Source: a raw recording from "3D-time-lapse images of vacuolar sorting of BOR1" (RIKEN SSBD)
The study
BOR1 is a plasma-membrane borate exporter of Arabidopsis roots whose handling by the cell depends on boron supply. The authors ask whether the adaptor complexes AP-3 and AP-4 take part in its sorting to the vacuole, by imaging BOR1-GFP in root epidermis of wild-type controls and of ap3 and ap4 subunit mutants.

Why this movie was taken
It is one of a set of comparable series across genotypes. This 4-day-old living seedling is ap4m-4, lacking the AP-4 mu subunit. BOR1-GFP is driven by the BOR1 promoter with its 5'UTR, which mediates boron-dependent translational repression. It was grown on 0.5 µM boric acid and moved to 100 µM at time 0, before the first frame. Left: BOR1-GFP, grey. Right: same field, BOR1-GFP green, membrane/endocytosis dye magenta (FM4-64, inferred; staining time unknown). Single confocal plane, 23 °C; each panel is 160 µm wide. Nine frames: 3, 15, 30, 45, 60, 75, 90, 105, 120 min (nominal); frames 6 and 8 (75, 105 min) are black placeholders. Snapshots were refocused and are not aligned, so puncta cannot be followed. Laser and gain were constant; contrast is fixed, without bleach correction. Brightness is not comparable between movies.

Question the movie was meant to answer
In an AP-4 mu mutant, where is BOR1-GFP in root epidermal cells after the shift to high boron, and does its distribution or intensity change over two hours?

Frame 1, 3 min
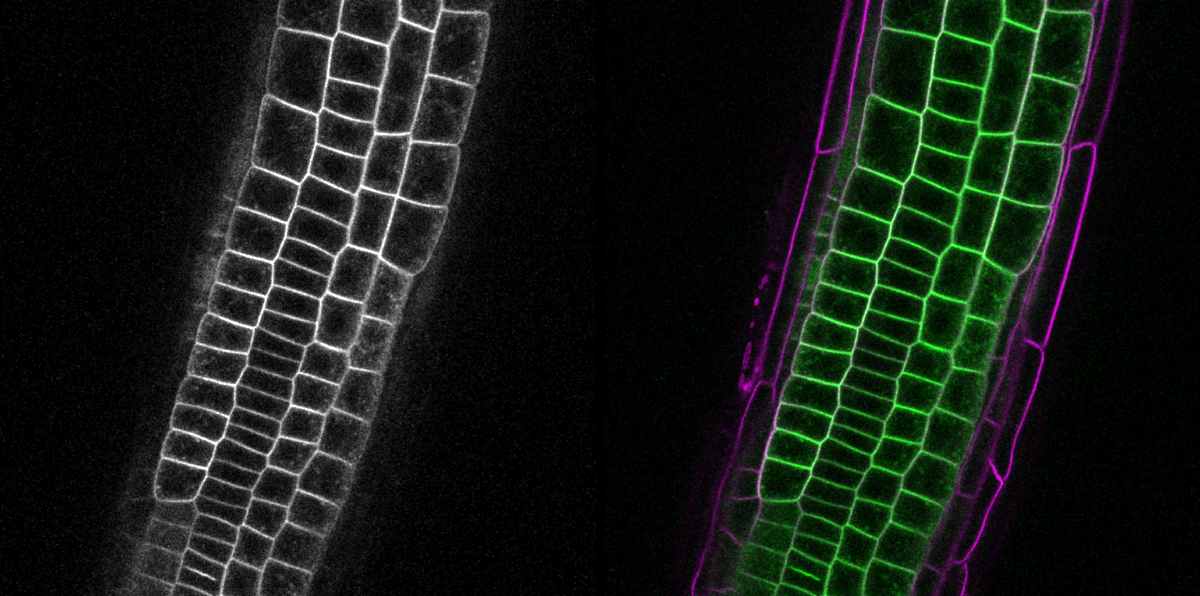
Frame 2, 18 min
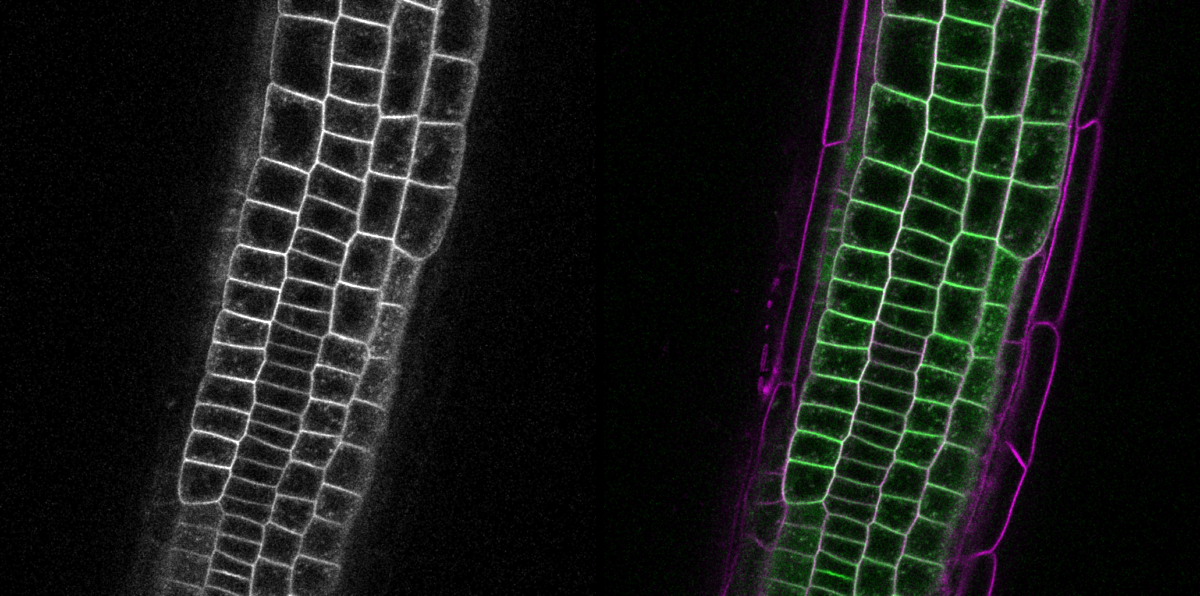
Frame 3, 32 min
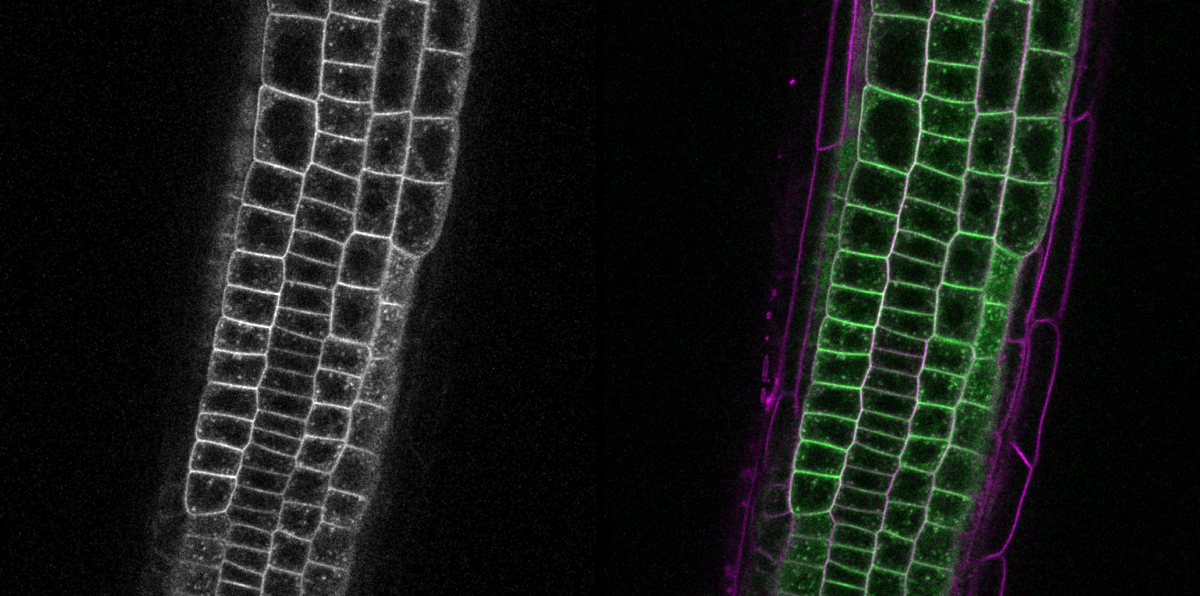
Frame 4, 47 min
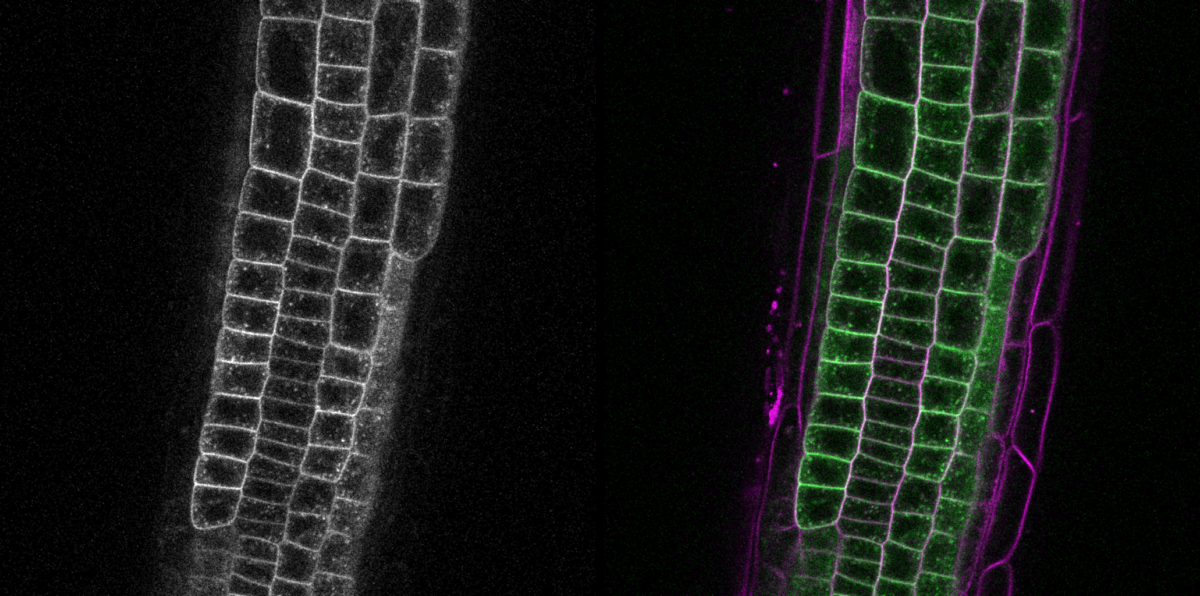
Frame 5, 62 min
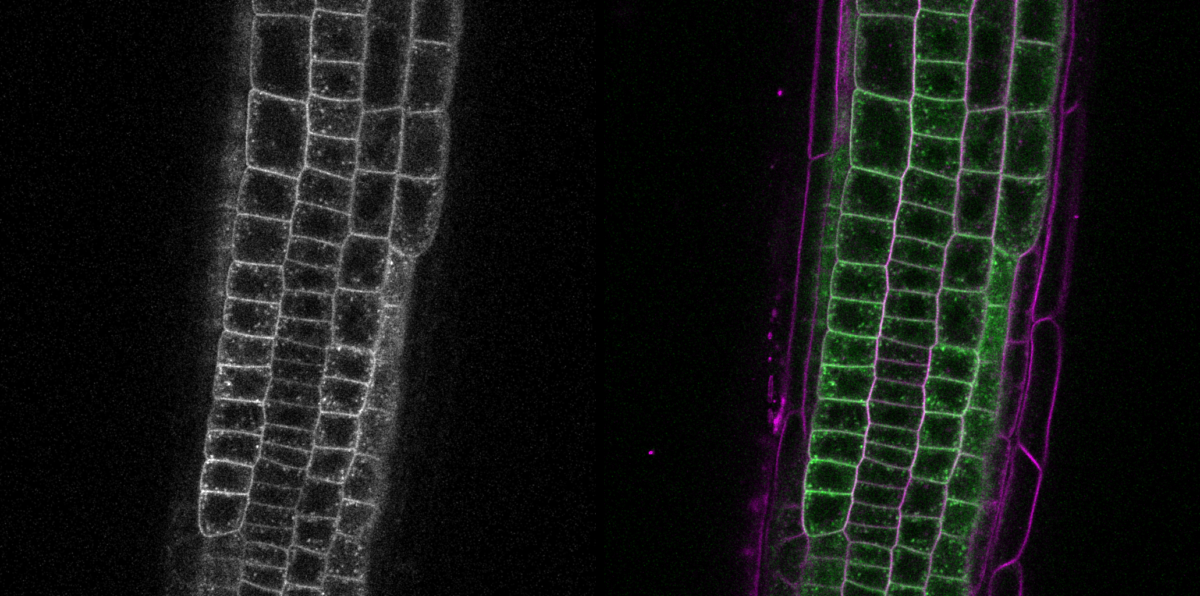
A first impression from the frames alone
Without AP-4 mu, cells still internalise and lose BOR1, but puncta persist and a membrane pool remains after two hours. Seen: puncta rise from 3 to 47 min, hold at 62 min and remain bright in some short cells at 91 min; clear but weak outlines persist at 120 min, at about a third of the starting level in my notes. Earlier comparison with two wild-type roots found an earlier puncta peak and only 13-15% of outline signal left. Established: AP-4 acts at the trans-Golgi network. Inference: AP-4 loss probably slows onward sorting of BOR1 rather than blocking uptake. Slower surface removal, or continued recycling or synthesis refilling the membrane, would look similar. Each series is one root.

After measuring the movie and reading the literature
Roots lacking AP-4 clear a boron transporter slowly
After a switch to plentiful boron, three filmed AP-4 mutant roots (one per mutant line) took 66 to 90 minutes to lose half of their surface BOR1 signal, against 40 to 45 minutes in two normal roots, and their bright internal dots faded later; why is not shown.

BOR1 exports borate from root cells. When boron becomes plentiful it is ubiquitinated, internalised, passed through the TGN/early endosome and multivesicular bodies, and degraded in the vacuole (PMC8136889). AP-4 occupies a vacuolar-trafficking zone on the plant TGN (PMC7997971), so it is a plausible sorter.

First, what could not be tested: uptake apart from recycling, old against new protein, arrival in the vacuole, rescue, replicate roots and unexposed controls. The mechanism therefore stays open.

The reader's description of the ap4m-4 root holds. The outline falls steadily to about 0.30 of its start by 120 min. Puncta rise to 47 min, hold at 62, are at 82% of peak at 91 and about half at 120. The brightest late puncta lie in the lower outer files; the central file of very short cells has few.

The comparison extends to all five roots opened. Half of the outline is lost in 40-45 min in two of two wild-type roots and in 66-90 min in three of three mutant roots, one per allele. At 120 min wild type keeps 0.10-0.11 and mutants 0.20-0.31. Halves of each root agree. Chance and a visible difference in optical section remain possible. One correction: under a noise-scaled threshold, wild type at 91 min has as many puncta as the mutants; theirs are brighter.

The interpretation needs changing. If AP-4 loss only slowed onward sorting while uptake and net surface loss were normal, mutant puncta should overfill. They do not: at half outline loss, three of three mutants have fewer puncta per starting outline (10.6, 7.5, 7.9) than either wild type (13.4, 11.9), for all five puncta readouts. In fits, slower net surface loss beats slower clearance alone in ten of ten variants and five of five leave-one-root-out runs. Slower clearance in addition helps in nine of ten, but not in the noise-scaled, shared-scale variant, so it is less certain. A delay in onset alone fits as well as slower surface loss alone, though less well than the two-part model.

One coherent but untested account is that cargo not sorted to the vacuole is recycled, so a TGN defect appears as slow surface loss. Slower uptake would look much the same. Single planes were used without projection; clipping, smoothing and fixed contrast can bias fractions and dim puncta counts, but are unlikely to make the whole gap.

The effect is probably not new. The record says the series were made to ask whether AP-4 sorts BOR1, and file names place them in Figure 2A. The paper was not found in ten searches, so its claim is inferred. What may be added is that puncta are not overfilled at matched surface loss.

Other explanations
1. Slower primary uptake with normal later sorting (about 30%). FOR: net surface loss is the parameter that matters in 10 of 10 fits, and puncta are not overfilled. AGAINST: slower clearance as well improves 9 of 10 fits; AP-4 localises to the TGN vacuolar-trafficking zone (PMC7997971).

2. Delayed onset, e.g. slower boron access or response (about 10%). FOR: letting only the lag differ fits as well as letting only net surface loss differ (AICc 54.2 against 57.2; lags 13 and 43 min). AGAINST: lag plus surface loss (38.6) and surface loss plus clearance (25.8) fit better; root-cap cells are present in the WT dye panel viewed too; ap4m-4 puncta already rise by 18-32 min.

3. Continued synthesis refilling the membrane. Not testable here. The boron-repressed 5'UTR is in all five lines, which argues weakly against it.

4. Focal depth or root zone (about 10%). FOR: WT fields are wider with clear nuclei, mutant fields narrower, so section is confounded with genotype. AGAINST: each root is its own reference and all halves keep the gap.

5. Bleaching. Seven snapshots in every series, but no unexposed control, and laser settings between movies are not known to match.

6. Image processing. Gamma was reversed. Fixed contrast, clipping at 3 min and black level could shift fractions, especially in late dim WT frames, but a two- to threefold gap in outline and total signal is larger than the clipping suggests. Light smoothing and shrinking can merge or erase dim puncta, so counts are less safe than summed brightness. Single planes, no projection; only seven snapshots, so peak times are coarse.

7. Chance between roots, 3 against 2. Not excluded.

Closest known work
Nearest opened: PMC8136889 (passages read). Same protein and same 100 uM shift; WT BOR1-GFP is rapidly internalised and degraded while BOR1(K590R), lacking the ubiquitination site, stays in the membrane for 120 min. It reviews constant endocytosis to the TGN/early endosome and recycling at low boron, routing to multivesicular bodies and vacuole at high boron, and that boron-induced degradation needs DRP1A but not AP-2. It differs in blocking ubiquitination of the cargo; the passages returned did not mention AP-3 or AP-4.

PMC7997971 (passages read): AP-4 sits in a vacuolar-trafficking zone of the plant TGN, apart from AP-1 and clathrin. Same adaptor and tissue; no boron shift, and a search of its text for BOR1 returned nothing.

PMC12517565 (opened for Arabidopsis/BOR1 passages only): AP4 and tepsin in trans-Golgi to plant-like vacuole transport in Toxoplasma; other organism.

PMC6446798, BOR1 polarity and AP-2: tried, not in the open collection.

Left as possibly new relative to what was opened: the AP-4 dependence of BOR1 clearance (which the source study was designed to show) and the finding that mutant puncta are not overfilled at equal surface loss.

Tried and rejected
Watershed segmentation over-segmented late dim frames; replaced by a curvature-based ridge trace checked by overlay, same trend. A single puncta threshold was not trusted: fixed thresholds of 20, 30, 60 and 90 and a noise-scaled one with an inverted-image null were compared, and five readouts (20, 30, 60, noise-scaled, and 30 kept farther from walls) were carried through fits with shared or per-root scale. Results against the reading: noise-scaled puncta numbers at 91 min do not differ; one of ten fits does not need slower clearance; lag-only fits as well as surface-loss-only; by the noise-scaled readout WT puncta exceed the mutants' at matched outline. Dye/GFP overlap was near chance from 32 to 91 min and unreliable at 3-18 min; not used to name the compartment, since red gain changed in several series. Models with only recycling altered (AICc 59.0), or only clearance altered plus shared recycling (61.2), fit worse than altering both recycling and clearance (36.2), but recycling rates ran to the bound. ap3 movies were not offered.

